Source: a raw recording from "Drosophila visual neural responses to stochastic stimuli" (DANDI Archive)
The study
The authors alter ion channel expression in single cell types of the fly's motion-detection circuit and ask how the timing of excitatory and inhibitory inputs sets the speed tuning of motion detection. T4 cells (light edges) receive excitation from Mi1 and Tm3 and inhibition from Mi4 and CT1.

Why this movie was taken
It is one recording of many, collected to measure visual responses of circuit neurons in control and manipulated flies. This one, from a living female Drosophila, is labelled Tm3_GC6f_Mi1, read as a genetic control with the Mi1 driver and no manipulation. Two-photon imaging (930 nm) of Tm3 neurons in the optic lobe; GCaMP6f brightens as calcium rises. One fluorescence panel; no label names the structures or layers. The clip is an excerpt (raw frames 3259-4038 of 11577), 4 averaged per frame, 195 frames about 0.31 s apart, 0-59.69 s, assuming 13 Hz (the series header says 3 Hz, taken to be an error). Fast responses may be blurred by averaging. Already motion-corrected, so jumps or black margins may occur; 1 px smoothing, fixed contrast, no bleaching correction. Scale not recorded; view may be rotated or mirrored. The session used visual stimuli, but those shown during this clip are not stored; stripes or uniform flicker are probably stray stimulus light.

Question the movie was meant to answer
Does Tm3 calcium fluorescence change over time in this control fly, and if so where and when?

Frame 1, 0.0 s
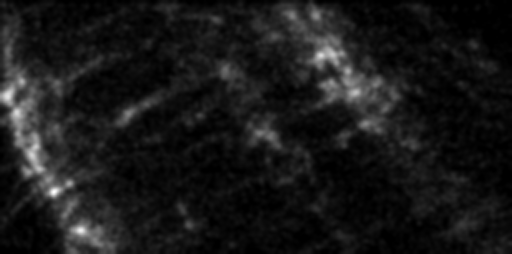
Tm3 neurons carry news of brightening through the fly's visual system. Each is a transmedullary cell: from other work, its dendrites lie in medulla layers M1 and M5, where the lamina cell L1 is a major input, and its output arbor lies in M9/10 (PMC6845231), with a further arbor in the lobula. L1 releases glutamate and hyperpolarizes when light rises, so Tm3 is freed to depolarize, although this sign inversion depends on several glutamatergic and GABAergic synapses rather than one (PMC6845231). Calcium then enters and promotes acetylcholine release onto T4 dendrites in layer M10, alongside Mi1 and against delayed inhibition from Mi4 and CT1. That relative timing helps set which speeds T4 prefers. This fly, read as an unmanipulated control, supplies the normal Tm3 timing.

The arbors stack in layers here: a narrow curved band of bright varicosities on one side, a broader clumped band opposite, and fainter patches between, with thin oblique processes that are probably axons linking layers. Which layers these are is uncertain, but axons running straight between levels suggest that all lie within the medulla, since a chiasm separates medulla from lobula. Tm3 arbors in M10 show no precise match to single columns (PMC5435463), so the clumps need not be separate columns. GCaMP6f brightness mixes calcium with expression and the amount of membrane in focus, so one frame gives a baseline, not evidence of which cells are active.

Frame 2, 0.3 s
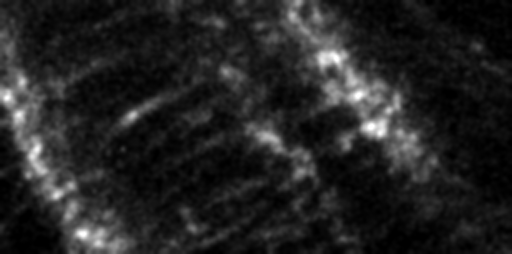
Some Tm3 arbors have probably taken in calcium within about a third of a second. GCaMP6f brightens along the broad band, by about a third in the upper clusters and more than twofold at the end that was dimmest, where a faint patch becomes a dense, compact cluster of varicosities. The intermediate patches beside it brighten too, and several thin parallel processes running from them toward the narrow band become visible, while that band changes little except at its lower end, which brightens by about 40%. Several layers of neighbouring columns brightening together would fit depolarization spreading through whole Tm3 cells, perhaps because local brightening released them from L1 inhibition, but no stimulus record confirms this.

A small shift in focal depth could also bring new arbors and axons into view, and the altered varicosity pattern leaves that open; a return to baseline with the same shapes would favour calcium.

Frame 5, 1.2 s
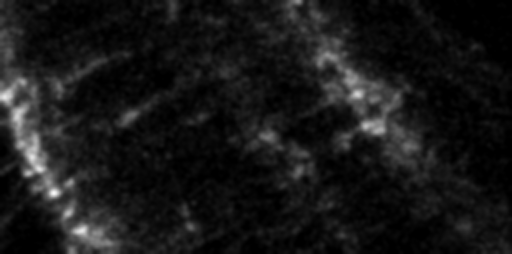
The Tm3 arbors that lit up at 0.3 s are now probably clearing calcium. GCaMP6f falls along the broad band, steeply in the first third of a second at its brightest clumps and more gradually after, while the intermediate patches and most of the thin columnar axons fade too. The main varicosity clusters keep their positions and outlines as they dim, so this favours a calcium transient over a change of focus. A decline over about a second fits membrane repolarization, calcium removal by pumps and exchangers, and the indicator's own slower unbinding, so the voltage response was probably briefer.

Most of the narrow band stays bright, but its lower end loses about a fifth, fading with the lower part of the broad band that lies along the same axons. The steadier arbors may hold more indicator or resting calcium, or belong partly to columns that did not respond, and their steadiness argues against a global drop in signal. One axon leading into that band becomes clearer as others fade, so slight focal movement probably still contributes.

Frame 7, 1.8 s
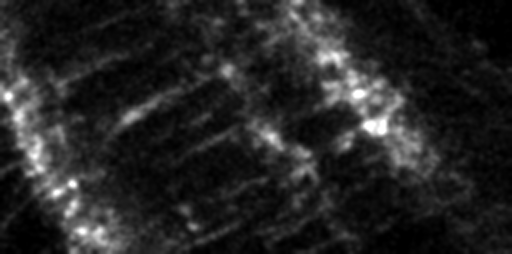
Tm3 arbors are probably taking in calcium a second time, about a second and a half after the first rise. GCaMP6f recovers slightly by 1.5 s, then climbs steeply by 1.8 s along the broad band, in the intermediate patches and in several thin columnar axons. In the broad band, the same varicosity clusters brighten in place with nearly unchanged outlines, which supports calcium entry over new arbors drifting into focus. The return also shows that the earlier fade was not bleaching. Repeated release from L1 inhibition, as light rises again, could drive this, but two rises do not establish a rhythm and spontaneous activity remains possible.

The narrow band gains modestly, by about 15% over most of its length and about a third at its lower end, against 80% in the broad band. If its arbors belong to the same cells, calcium entry may differ between layers, perhaps through local channel density or synaptic input. Several axons reappear before the broad band's steepest rise, so a slight focal shift may still add to their visibility.

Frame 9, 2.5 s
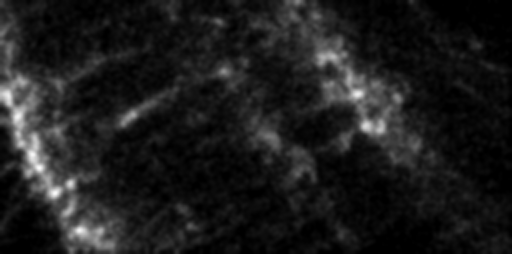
Tm3 arbors are probably clearing calcium again, ending the second rise within about two-thirds of a second. GCaMP6f falls in two similar steps through the broad band, where the brightest varicosity clusters keep their places as they dim, while the intermediate patches fade and several thin columnar axons sink into background. Calcium entry has probably slowed enough for pumps and exchangers to outpace it.

The light may have dimmed, or it may have stayed up: in other recordings Tm3 responds transiently to brightening, partly because its L1 input adapts. Such brief excitation would help T4 detect a passing edge rather than steady light.

The narrow band holds its brightness and looks more continuous along its middle, and one thick axon remains visible while its neighbours vanish. These could be less responsive cells or compartments, but altered fine detail in both bands suggests that a small focal shift contributes.

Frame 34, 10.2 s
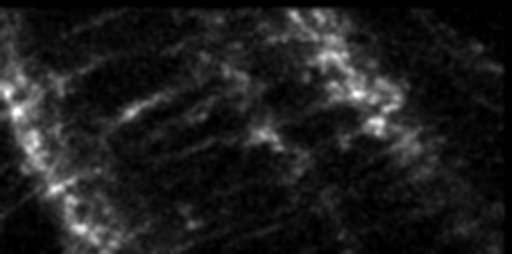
Tm3 cells in the upper columns probably take in a large calcium load at 5.5-5.8 s, just as cells in the lower columns lose theirs, so neighbouring arbors stop rising and falling together. Until then the compact lower cluster varies most, peaking at 3.4 s and dipping at 4.0 s. At 5.5 s GCaMP6f jumps by about 60-75% in the upper clusters within one averaged frame and the upper intermediate patch joins in, while the arbors beyond the compact cluster fade; by 6.2 s the compact cluster has lost about 40% of its signal. Varicosities changing in opposite directions without moving would fit two groups of Tm3 cells viewing different parts of a scene, with light rising over one as it falls over the other. The upper signal then declines over about two seconds, until all clusters are low at 7.7 s, and recovers only unevenly after.

The narrow band also loses about a fifth by 6.2 s, so it is not an inert reference. A motion-correction margin appears from 6.5 s and the tissue skews slightly, and by 10.2 s the narrow band has broken into separate varicosities. The newly distinct arc of varicosities in the broad band at that time therefore probably owes much to movement.

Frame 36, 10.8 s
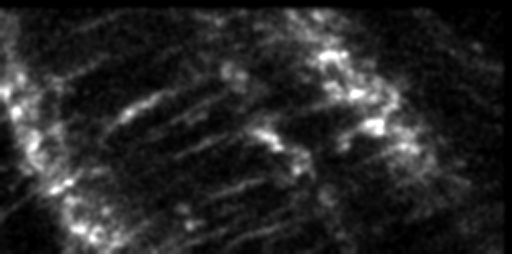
Tm3 arbors in several columns are probably taking in calcium together, with the lower columns gaining most. GCaMP6f holds or dips slightly to 10.5 s, then jumps by 10.8 s: the arbors beyond the compact lower cluster gain about 80%, the compact cluster half and the upper clusters 40-60%, all in nearly fixed positions. The intermediate patches sharpen into bright clumps, and several parallel axons linking the layers stand out. A rise within one averaged frame along both axons and arbors fits fast depolarization spreading through whole cells, as if light had risen over many columns at once. It comes about ten seconds after the similar joint rise at 0.3 s, with an upper-column surge roughly midway between, so a repeating stimulus is possible, though spontaneous activity is not excluded.

The narrow band gains too, by about a fifth over most of its length and nearly a third at its lower end, so its arbors take part weakly. The arc of varicosities in the broad band brightens with its neighbours, as expected if it carries the same calcium response. Some axons emerge before the jump, so a small focal shift probably accompanies the calcium rise.

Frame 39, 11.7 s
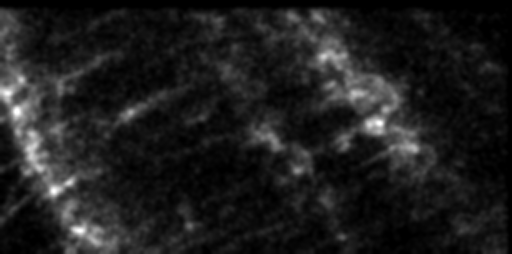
Tm3 arbors are probably clearing the calcium that entered at 10.8 s, over about a second, much as after the first rise. GCaMP6f falls step by step through the broad band while its main varicosity clusters keep their places, and the intermediate patches dim with them, which supports a calcium transient at 10.8 s. Clearance looks uneven: the cluster toward the band's upper end is back near its earlier level by 11.4 s, whereas the compact cluster and the arbors beyond it stay clearly raised then and dim only by 11.7 s. Those lower cells may have taken in more calcium or stayed depolarized longer.

The thin columnar axons fade over the same interval and have lost their gain by 11.4 s, alongside the upper clusters rather than clearly ahead of all the arbors. Thin processes also slip easily out of focus, so their timing is a weaker guide than that of the varicosities.

Most of the narrow band holds its signal until 11.4 s, but the gain near its lower end fades steadily, fitting weak participation there. Steady axons entering this band argue against a global signal loss.

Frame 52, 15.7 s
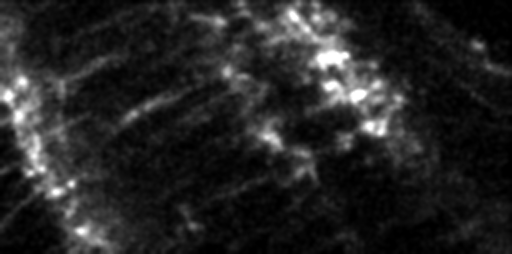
Tm3 arbors probably take in calcium twice more, and the second rise favours different columns from the first. GCaMP6f sinks to a low by 13.5 s, so clearance continued well past the second or so described earlier. By 14.5 s the broad band brightens again, most strongly in the compact cluster toward its lower end. It dims by 15.1 s, then surges by 15.7 s, now strongest in the upper clusters, which gain over 50% in one averaged frame, while the compact cluster stays just below its 14.5 s level and the arbors beyond it dim. The main clusters keep their places, which favours calcium entry.

The upper columns surged in the same way at 5.5 s, ten seconds earlier and again as the lowest arbors faded, so light may be alternating between two parts of the scene. Fine processes running along the outer side of the broad band brighten with the upper clusters. They could be Tm3 axons on their way to the lobula, in which case the broad band would be the deep medulla. The narrow band climbs by about a quarter from 13.5 s to 15.1 s and then slips, ahead of the upper surge, so its arbors follow the lower columns' phase more than the upper.

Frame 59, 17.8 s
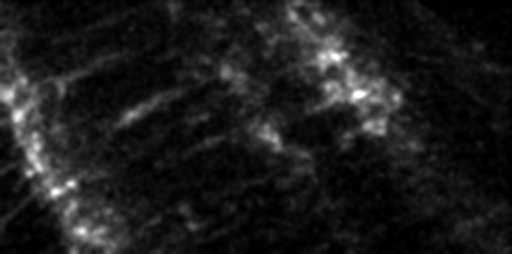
Tm3 arbors in the upper broad band are probably clearing calcium, after entry outpaced removal until about 16.0 s. GCaMP6f swells slightly in their large clusters at 16.0 s, then falls stepwise to 17.8 s while the varicosities shrink in place, which supports a calcium decline. One varicosity near the band's middle stays bright longest. The fall takes nearly two seconds, longer than GCaMP6f unbinding alone usually needs in other neurons, so depolarization and calcium entry probably tapered off rather than stopping at once.

The compact lower cluster follows a different course, dimming by 16.0 s, partly recovering at 17.2 s and fading again. A small second calcium entry in those columns is possible, but the intermediate patch and thick axon dip and recover at similar times, and several thin axons emerge at 17.2 s, so a focal tilt explains this at least as well. The narrow band loses about a fifth between 15.7 s and 16.6 s and stays lower, except for a brief recovery of its lower end at 17.2 s. Its fall coincides with the lower arbors' fade, as it did after 5.5 s.

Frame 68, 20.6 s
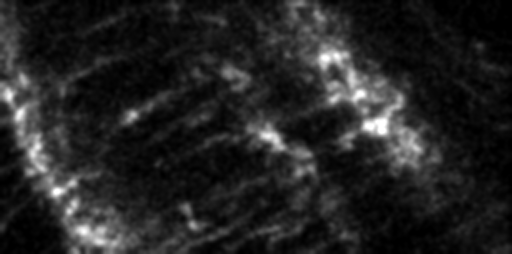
Tm3 arbors toward the lower end of the broad band probably take in calcium abruptly, while their upper neighbours stay nearly level. From 17.8 s to 20.3 s the lower arbors stay dim and the upper clusters hold a modest plateau; then by 20.6 s GCaMP6f in the compact lower cluster rises by over 50% in place and the dim arbors beyond it more than double into a distinct patch. The lower extension of the intermediate patch and several thin axons brighten too. Because these probably lie along the same group of columns, the rise fits whole-cell depolarization there, perhaps from light rising over one part of the scene. It reverses the bias at 15.7 s and comes about ten seconds after the 10.8 s rise and twenty after the first, which makes a repeating visual drive more likely.

The main lower intermediate patch behaves differently, brightening from 18.8 s, well before this jump. The thick axon and upper intermediate patch also brighten, then fade by 20.6 s. They may follow other columns, but a focal tilt could contribute, since some lower axons appear by 20.3 s. The narrow band, dimmest near 19.7 s, regains about 15%, and its lower end brightens by about a third with the lower columns.

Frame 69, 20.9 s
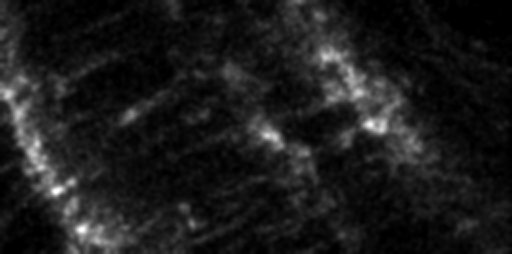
Tm3 arbors may already be losing some of the calcium that entered at 20.6 s, although part of this fall is probably not calcium. GCaMP6f drops within one averaged frame by about 30% in the compact lower cluster and by more in the arbors beyond it, while the intermediate patches dim and several thin lower axons fade. The compact cluster keeps its place and separates into two varicosities with a dimmer gap, as expected when a saturated patch loses signal. A fall this quick is compatible with GCaMP6f unbinding after short calcium entry, unlike the slow decline after 16.0 s.

However, the upper clusters drop by 30% too, although they had stayed nearly level before the lower ones jumped, and the thick axon loses about a fifth and the narrow band a tenth, more at its lower end. Loss in every layer at once is what a slight shift of the tissue or focal plane would give. A shared fall in excitation could also do it, but this single step is weak evidence that the lower columns' response has ended.

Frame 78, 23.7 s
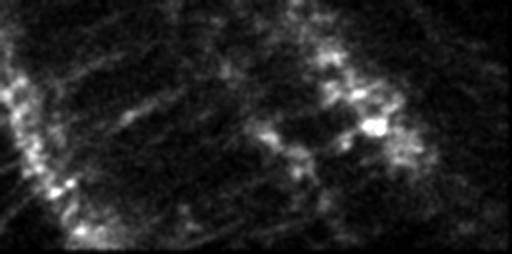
Tm3 arbors across the broad band probably take in calcium again, starting in the compact lower cluster. The drop at 20.9 s proves brief: GCaMP6f in the lower arbors rebounds at 21.2-21.5 s, so the lower columns were still active, and only then does the whole field sink to a low at 22.5 s. The compact cluster brightens sharply from 22.8 s to 23.1 s and keeps climbing to 23.7 s, when it saturates, and the upper clusters catch up mainly by 23.7 s, joined by the short branch beside the compact cluster and the arbors beyond it.

This order could mean that light rose earlier for the lower columns, but a stronger response or more indicator there would also make its rise visible sooner. The varicosities brighten in place, and the intermediate patches, thick axon and thin lower axons recover at 23.1 s too, so calcium entry probably reaches several layers, with some help from focus. The narrow band gains about a fifth and its lower end up to 40%, so it joins the lower columns' rise more weakly.

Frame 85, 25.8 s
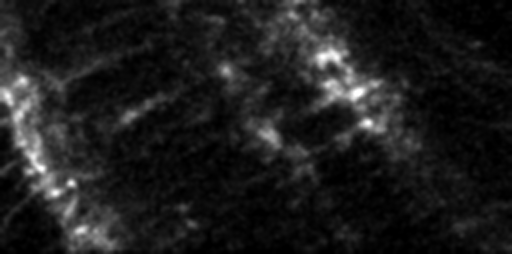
Tm3 cells in the lower columns probably lose their calcium at 25.8 s just as their upper neighbours gain, so the activity shared since 23.7 s ends in opposite directions. GCaMP6f in the compact lower cluster stays high at 24.0 s, drops sharply by 24.3 s, then wavers with recoveries at 24.6 s and 25.2 s before falling away, until one of its two varicosities is nearly lost by 25.8 s. The arbors beyond it and the lower extension of the intermediate patch follow the same course. The upper clusters sink until 24.9 s, then brighten in place at 25.2 s and more strongly at 25.8 s, with a dip between. Light falling over one part of the scene while rising over another could produce this split, which came at 5.5 s and 15.7 s as well, about ten seconds apart.

At 25.2 s the thick axon can be followed to the upper intermediate patch, suggesting that both belong to one column. That patch brightens with the upper clusters, as expected for shared columns, but a focal tilt could produce the same gradient. Most of the narrow band keeps its level, while its lower end fades by about a fifth with the lower columns.

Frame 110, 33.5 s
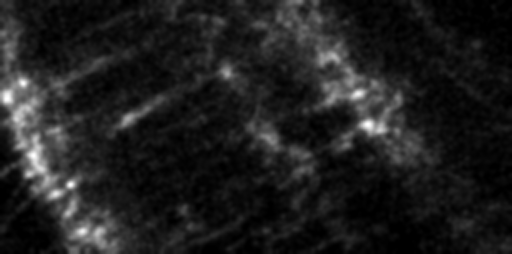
The balance of Tm3 activity passes from upper to lower columns, and the change back is fairly abrupt. GCaMP6f in the upper clusters climbs further to a peak at 26.5 s and falls steeply by 28.0 s, then rises briefly twice more: at 28.6 s, and at 29.8 s, when the thick axon and the upper intermediate patch light up together. By about 31 s the upper clusters are at a low. The upper columns' excitation therefore comes as separate bouts, not one slow decline. The compact lower cluster stays dim from 27.7 s until 30.8 s, then nearly doubles by 31.4 s, regaining both varicosities, and the short branch beside it, the arbors beyond and thin lower axons brighten too. Light rising over the lower columns' part of the scene could do this; similar rises came at 0.3, 10.8 and 20.6 s. By 33.5 s the compact cluster is still bright, while the arbors beyond it have dimmed.

The thick axon links visibly to the upper intermediate patch at 28.3, 29.8 and 33.5 s, and at 29.8 s both flash together, supporting one column. The narrow band loses about a quarter by 29.2 s and regains it by 33.5 s, rising with the lower columns but more slowly.

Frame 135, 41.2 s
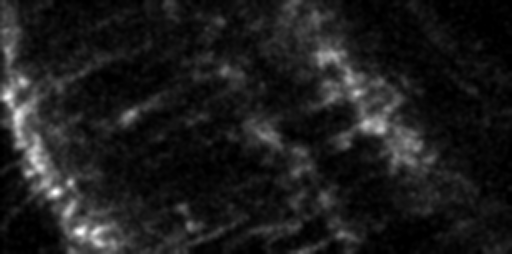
Tm3 cells in the upper columns probably take in calcium strongly between 35.1 s and 36.0 s, then the balance returns to the lower columns. GCaMP6f nearly doubles in the uppermost cluster of the broad band, which keeps its place, and the thick axon, upper intermediate patch and main lower intermediate patch brighten too, as expected if they share columns. Meanwhile the compact lower cluster loses half its signal by 36.3 s and the arbors beyond it dim, so the drive is not uniform. The upper clusters lose much of the gain by 37.5 s but mostly remain raised until 40.3 s, suggesting that some calcium entry persisted.

Apart from a brief recovery at 38.8 s, the compact cluster stays dim until 40.3 s, then brightens by 40.9-41.2 s with the arbors beyond it and thin lower axons, as upper clusters fade. Both switches come about ten seconds after their predecessors near 26 s and 31 s, so an alternating visual drive is more likely than a chance focal tilt, although new axons and a smoother narrow band suggest some tilt. The narrow band falls by about 30% between 35.4 s and 40.0 s, then begins to recover with the lower columns.

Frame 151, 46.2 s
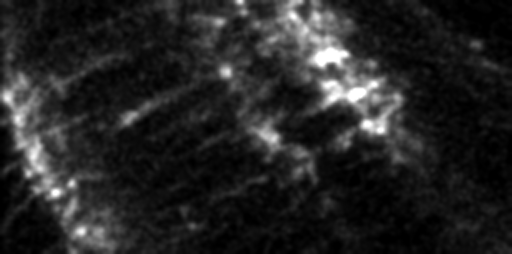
Tm3 cells in the upper columns probably take in a large amount of calcium between 45.5 s and 46.2 s, giving one of the strongest upper responses so far. Before that, the lower columns keep the lead: GCaMP6f in the broad band is low at 41.5-42.5 s, then rises at 42.8-43.1 s, most in the compact cluster, with the intermediate patches and the thick axon joining. The whole band sinks again by 45.5 s. The upper clusters then brighten in place until their centres saturate, and arbors toward the band's upper end join in. The compact lower cluster recovers too, but the arbors beyond it stay dim, so the drive favours upper columns, as if light rose over their part of the scene, ten seconds after the 36.0 s surge.

The upper and main lower intermediate patches brighten with this surge, and a faint process pointing from the upper clusters toward the lower patch strengthens, supporting shared columns. The thick axon, clearly joined to the upper patch since 42.8 s, gains only modestly from its low at 45.5 s, so it may be less responsive or slightly out of focus. The narrow band climbs until about 45 s, while the lower columns are active, and is slightly lower by 46.2 s.

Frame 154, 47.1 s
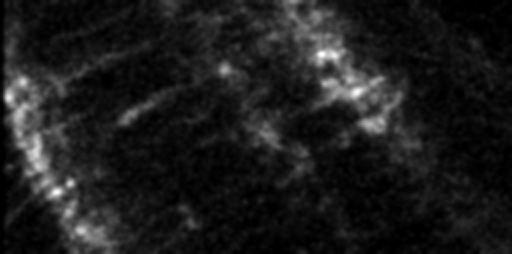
Tm3 cells in the upper columns are probably clearing the large calcium load of 46.2 s straight away, with no plateau. GCaMP6f falls at every step to 47.1 s, and the saturated upper clusters shrink in place to small bright cores, which supports a true calcium peak. Calcium entry probably stopped or slowed sharply, unlike the drawn-out decline after 16.0 s, as if light fell again or the cells' transient response to brightening ended.

The compact lower cluster loses most of its gain by 46.8 s and then levels off, while the upper clusters are still falling. Its columns may have taken in less calcium, but saturation could also hide the start of the upper decline. The intermediate patches dim as well, and the process pointing from the upper clusters to the lower patch weakens with them, as expected for shared columns. Several thin axons fade by 46.5 s, where slight focal movement may contribute. The thick axon and narrow band hold their signal, so this is not a global loss.

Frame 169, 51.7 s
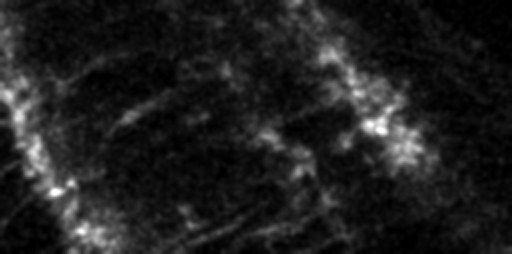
Tm3 cells in the lower columns probably take in calcium strongly by 51.7 s, after clearance of the 46.2 s load bottoms out near 48.0 s. GCaMP6f recovers modestly in the upper clusters by 48.6 s and in the compact lower cluster by 48.9-49.8 s. The arbors beyond it then double within one averaged frame at 51.1 s, with the short branch and thin lower axons. By 51.7 s the compact cluster nearly saturates in place and the lower intermediate patch brightens, while the upper clusters stay nearly level and the upper intermediate patch and thick axon fade.

This is the sixth such onset: rises in these arbors and thin axons began at 0.3, 10.8, 20.6, 31.1, 40.9 and 51.1 s, about 10.2 s apart, and surges of the upper columns at 5.5, 15.7, about 26, 36.0 and 46.2 s fall midway between. Spontaneous activity would rarely keep such time, and Tm3 in other control flies of this study also waxes and wanes roughly every ten seconds, so a repeating stimulus that alternates between two parts of the scene probably paces both groups. Other rises within each half-cycle show that the drive varies faster as well. Movement in step with the stimulus could add to the signal. The narrow band holds its level, with its lower end brightening.

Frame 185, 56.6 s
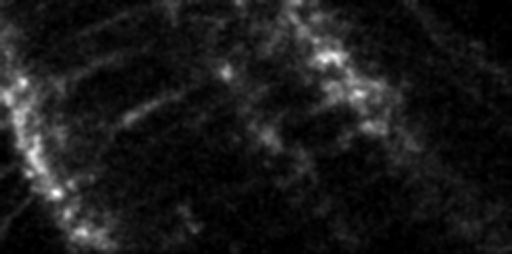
Tm3 cells in the lower columns probably stay active for about four seconds after 51.7 s, in repeated bouts, then lose their calcium while the uppermost arbors stay active. GCaMP6f drops by 52.6 s across the broad band; the compact lower cluster recovers at 52.9 s and dims by 53.8 s. By 55.1 s it saturates in place, while a middle varicosity and the upper clusters brighten too, so calcium entry spans many columns. This persists at 55.7 s, but by 56.6 s the compact cluster has lost more than half its signal and the arbors beyond it have nearly vanished. Light falling over only the lower columns' part of the scene could do this.

These bouts do not break the ten-second pattern, because they fall inside the half-cycle in which lower columns were active before, and its end near 56 s is on time. What changes is the upper response: only the uppermost cluster stays raised, without the sharp surge seen at 5.5, 15.7, 36.0 and 46.2 s, so these cells may have been driven less or adapted. The thick axon stays nearly level, which argues against a large focal shift. Most of the narrow band keeps its level, while its lower end loses about a fifth with the lower columns.

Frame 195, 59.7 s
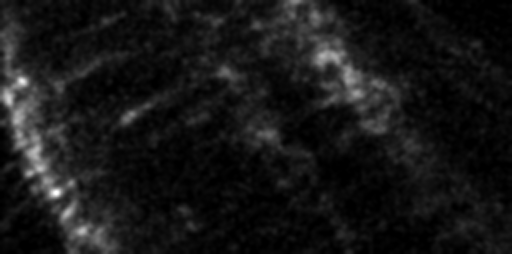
Tm3 cells in the uppermost columns probably hold their calcium for nearly another two seconds, then let it decline, leaving the broad band at one of its lower levels as the excerpt ends. GCaMP6f stays high in the upper cluster until 58.5 s, then falls in place by about a third within a second, while its neighbours nearer the middle drift down from 57 s. The compact lower cluster dims to 57.5 s, regains signal by 58.8-59.1 s with a small arc of arbor beside it, and loses it by 59.7 s: a weak, brief entry. The arbors beyond it stay dim, as in every earlier half-cycle led by upper columns. The thick axon stays steady, so a large focal shift is unlikely.

Overall, Tm3 calcium probably does change in this fly, with two groups of columns alternating about every five seconds in a cycle of about ten, and faster transients within each turn. The broad band and intermediate patches change most; the narrow band swings more slowly and weakly, and ends low after fading from 56 s. The regular timing points to visual drive, but without stimulus records neither its nature nor normal Tm3 response timing can be established here.

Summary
Tm3 neurons pass news of brightening to T4. From other work, light hyperpolarizes L1 and releases Tm3 from inhibition, through several glutamatergic and GABAergic synapses rather than one (PMC6845231); Tm3 then depolarizes, calcium enters its terminals, and acetylcholine excites T4 alongside Mi1, against inhibition from Mi4 and CT1. GCaMP6f reports only the calcium step.

Here, two groups of Tm3 columns probably take turns in a cycle of about 10.2 s. Lower columns switch on near 0.3, 10.8, 20.6, 31.1, 40.9 and 51.1 s and stay active, in bouts, for about five seconds; arbors beyond the compact cluster are then about twice as bright as in the other half. Upper columns surge as these fade, at 5.5, 15.7, about 26, 36.0 and 46.2 s, and decline over one to two seconds toward a lower, fluctuating level. Near 56 s only the uppermost cluster stays raised. The intermediate patches and axons join whichever columns they seem to belong to. The narrow band swings more slowly, by about 15-30%, highest as each lower-column turn ends. By 59.7 s the broad band is again dim. Bleaching is probably small, since most of the narrow band loses only a few per cent over the minute.

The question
Yes for change, place and timing; not for cause. Tm3 fluorescence changes repeatedly, most in the broad band and intermediate patches and least in the narrow band. Varicosities brighten and dim in place, and neighbouring groups move in opposite directions, which bleaching or a global signal change cannot produce. Small tissue movements account for about a fifth of the variation, and the alternation survives allowing for them. Evidence is weaker at 8-13 s, when the tissue skews, and at 20.9 s, when all layers dip in one frame. The ten-second timing, also found roughly in three other control flies, points to a repeating stimulus. The movie cannot show what that stimulus was, how quickly Tm3 responds, or how this control compares with manipulated flies.

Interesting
1. Upper and lower columns alternate, about five seconds apart. They are probably viewing different parts of a repeating scene, or parts where light rises at different times. High confidence in the alternation, moderate in visual drive. Test: align the full recording to stimulus times and map receptive fields with local flashes, then repeat in darkness.

2. The turns differ in shape: upper columns surge and decay, while lower columns keep responding for about five seconds. Their inputs may be a single brightening against a flickering or moving pattern; in other work, Tm3 responses to light steps are transient (PMC6845231). Low confidence, given averaging and saturation. Test: unaveraged voltage and calcium imaging of both groups during the same local light steps.

3. The narrow band follows only weakly and slowly, chiefly at its lower end. Tm3 calcium may be compartmentalized by layer, or this band may hold more resting indicator. In other control flies the matching band changes more strongly, so the weakness may be particular to this fly. Moderate confidence in the difference, low in its cause. Test: label single Tm3 cells with a calcium-insensitive marker and image all layers during full-field flashes.

